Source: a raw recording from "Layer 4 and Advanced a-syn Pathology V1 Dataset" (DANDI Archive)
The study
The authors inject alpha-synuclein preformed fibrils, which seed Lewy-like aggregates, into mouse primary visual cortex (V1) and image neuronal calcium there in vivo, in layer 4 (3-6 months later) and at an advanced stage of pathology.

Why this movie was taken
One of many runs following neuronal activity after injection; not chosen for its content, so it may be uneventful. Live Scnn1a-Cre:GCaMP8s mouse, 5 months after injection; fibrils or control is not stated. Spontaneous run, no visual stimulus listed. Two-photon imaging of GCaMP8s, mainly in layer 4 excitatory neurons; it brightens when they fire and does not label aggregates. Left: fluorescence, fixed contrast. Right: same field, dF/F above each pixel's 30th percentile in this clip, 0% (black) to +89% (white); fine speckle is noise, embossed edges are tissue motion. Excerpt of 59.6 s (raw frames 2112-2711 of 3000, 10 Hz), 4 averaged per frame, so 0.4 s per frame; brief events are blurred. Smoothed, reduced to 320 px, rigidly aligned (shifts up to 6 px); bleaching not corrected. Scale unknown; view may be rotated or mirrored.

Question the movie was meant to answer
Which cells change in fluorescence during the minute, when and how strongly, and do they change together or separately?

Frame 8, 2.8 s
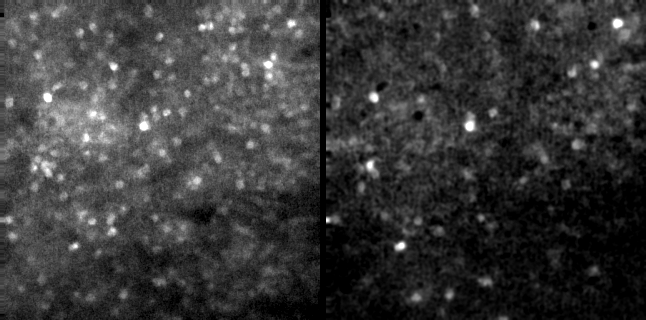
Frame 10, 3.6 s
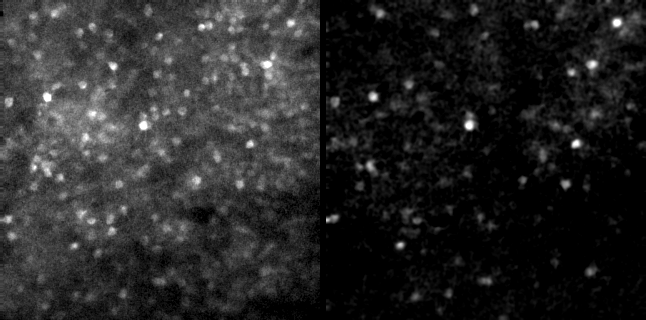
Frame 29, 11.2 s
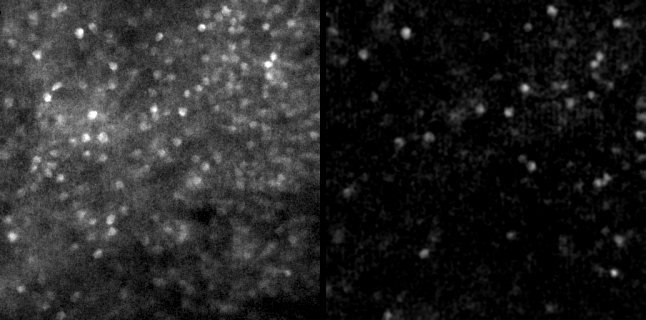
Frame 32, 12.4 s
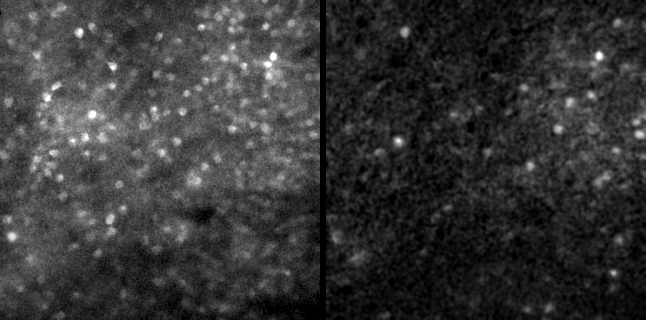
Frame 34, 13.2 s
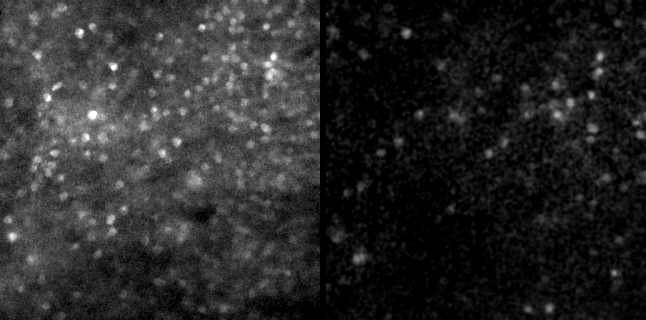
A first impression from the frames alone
Two sets of cells seem to take turns over tens of seconds. Seen: matching soma positions across the sheets suggests recurring sets, which the notes treat as separate bouts. The left-central neuron is elevated at 2.8-3.6 s, about 22-32 s and 59.6 s. The right-central soma is elevated at 8.4-11.6 and 25.2-30.4 s. The leading central neuron and the top neuron are instead active mainly at about 14-20 s and 36-51 s, and are weak or absent during 25-32 s. Inference: this could be slow switching between layer 4 ensembles, or a plane that alternates between two depths and so selects which somata look active. Some cells do not follow the scheme, and the reported mean pairwise correlation of about 0.05 argues against a strong population-wide switch. Either answer matters, because the depth version would imitate repeated bouts by 'favoured' cells.

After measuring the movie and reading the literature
One loose cell group brightens twice in a minute
In one minute of recording from mouse visual cortex, 14 of 49 cells that were bright in one period were bright again about 20 seconds later, but most cells did not follow a two-team scheme, and small shifts of the imaging depth could explain part of this.

First, what cannot be settled. Telling firing from focus needs a z-stack or an activity-independent channel, and a cause needs a behaviour record; none was supplied. Recurrence should be tested on all 3000 frames, and only 600 were available.

What is seen: the four named cells behave as the reader wrote. Central and top neurons are bright at about 13-20 and 36-53 s and low at 22-32 s; left-central and right-central are bright in between. Population activity has more long-lag structure than independently shifted traces (p=0.003). Of 49 cells on at 13-20 s, 14 are on again at 36-45 s (null 5.8, p=0.001), and the pattern correlation of 0.28 survives neuropil correction and removal of leading cells.

The two-team scheme is too strong. Only 23 of 177 cells fit it; that exceeds the null of 11 but leaves 154 outside. The 22-32 s set does not return at 1.6-4 s (8 of 38, p=0.24) or 57.6-59.6 s (5 of 38, p=0.80). Its overlap with 5.6-11.6 s is above the shift null (9 of 38, p=0.008), yet the pattern correlation there is -0.11. Left-central and right-central, supposedly partners, correlate at -0.04.

Firing or focus? For firing: somata stay visible when dim (91 of 96), width holds within 10% in 84 of 96, and onsets scatter over about 7 s. Against: centroids shift with brightness (0.53 versus 0.21 px), so only 53 of 96 keep both width and place; the top neuron's plateau lacks the variance expected of firing, and left-central's is inconclusive. The sharpest block change coincides with the largest displacement, PC1 correlates with displacement at borderline significance, dark texture and local alignment differ between epochs, and recurrence is carried by dim pedestals rather than strong events. Inactive texture matches activity, but it does so in all six movies, including one that moved under 2 px, so it cannot decide. I judge firing the larger part and focus or neuropil a minor part; that weighting is inference.

Long-lag structure occurs in 4 of 5 other movies, pattern return in none. Treatment is unknown and no source paper was found, so nothing here bears on synuclein. Slow single-cell activity in visual cortex without organised sequences is already described in PMC10781645. What remains is one weak, single recurrence.

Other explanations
1. Alternating focal plane as the main cause: about 20%; as a minor contributor, more likely than not. For: displacement episodes of several px, the largest at the sharpest block change, 21.6 s; PC1 versus signed displacement r=-0.41, borderline p=0.052; dark texture opposes between A and B (-0.36 to -0.45) and that of B returns at 36-41 s (0.29-0.37); local misalignment A-B 0.08 px versus B-B 0.04, within-A 0.06; resting-brightness change A-B 0.121 and A-B2 0.096 versus B-B 0.062, within-epoch 0.067-0.076; centroid shifts and the top neuron's flat plateau; a slightly unusual out-and-back jump at the 26.8 s displacement spike (-0.024, 95th percentile -0.032), which blur could also give. Against: inactive-texture matching is non-specific (r=0.84 here, 0.69-0.93 in all five others, 0.87 in the movie moving under 2 px); resting-brightness changes are as large in other movies that moved less (0.119, 0.127); displacement distance does not predict population distance (r=-0.10, p=0.11); onsets are scattered.
2. True two-state ensemble switching: about 10%. For: 23 strict cells against 11.1 expected; PC1 BIC favours two Gaussians over one (919 vs 944). Against: 154 of 177 do not fit; A does not return in its stated epochs.
3. Independent slow cells plus shared motion or neuropil only: about 15%. Fully independent traces are rejected (p=0.003), but that null also breaks shared motion.
4. Fibril pathology: untestable, treatment not stated.

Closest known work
PMC10781645 (opened, passages), the nearest: in its visual-cortex control a fraction of cells was ultraslow and periodic but not organised in sequences, with running speed suggested as a cause. Same: slow single-cell activity without a strict population scheme. Left as new: at most one weak recurrence (14 of 49 cells) in layer 4 in one minute, cause unknown.
PMC8376248 (opened in part): recurring spontaneous ensembles in layer 2/3 of awake mouse visual cortex; differs in layer and in following sets over days to weeks.
PMC7318612 (opened, passages): axial shifts of several microns during locomotion mimic synaptic activity; larger structures are said to be less affected. The same artefact as rival 1; differs in imaging boutons with a vessel reference volume.
PMC8643497 (opened, passages): fibril-seeded S1 layer 2/3, more spontaneous activity and more whisking-related correlation; alternating sets not mentioned in the passages read.
PMC8853659 (search abstract only): diverse arousal effects on cortical populations.

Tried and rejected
Inactive-texture blocks as a depth test: fail their control, since all six movies show them. Displacement spikes as a depth probe: inconclusive; 54.0 and 54.4 s were ordinary, 26.8 s marginally beyond the 95th percentile. Area of a dark hole: 451-458 px at 1.6-12 s and 397 px at 57.6 s versus 277-343 px elsewhere; it does not separate A (336-343) from B (277-337) but warns of a plane or brightness difference at the clip's ends. Repeated frames: none; saturation about 0.1% or less.
Processing: the 30th-percentile dF/F panel was not used for traces, which came from the linearised left panel. The rigid alignment cannot correct depth, tilt or within-frame distortion, so it could leave part of the effect. Averaging 4 frames hides brief events and makes bursts look like plateaus. A 60 s excerpt makes slow drift and slow cycling hard to separate, and one recurrence could be chance over 300 s. Display clipping may flatten the brightest somata.

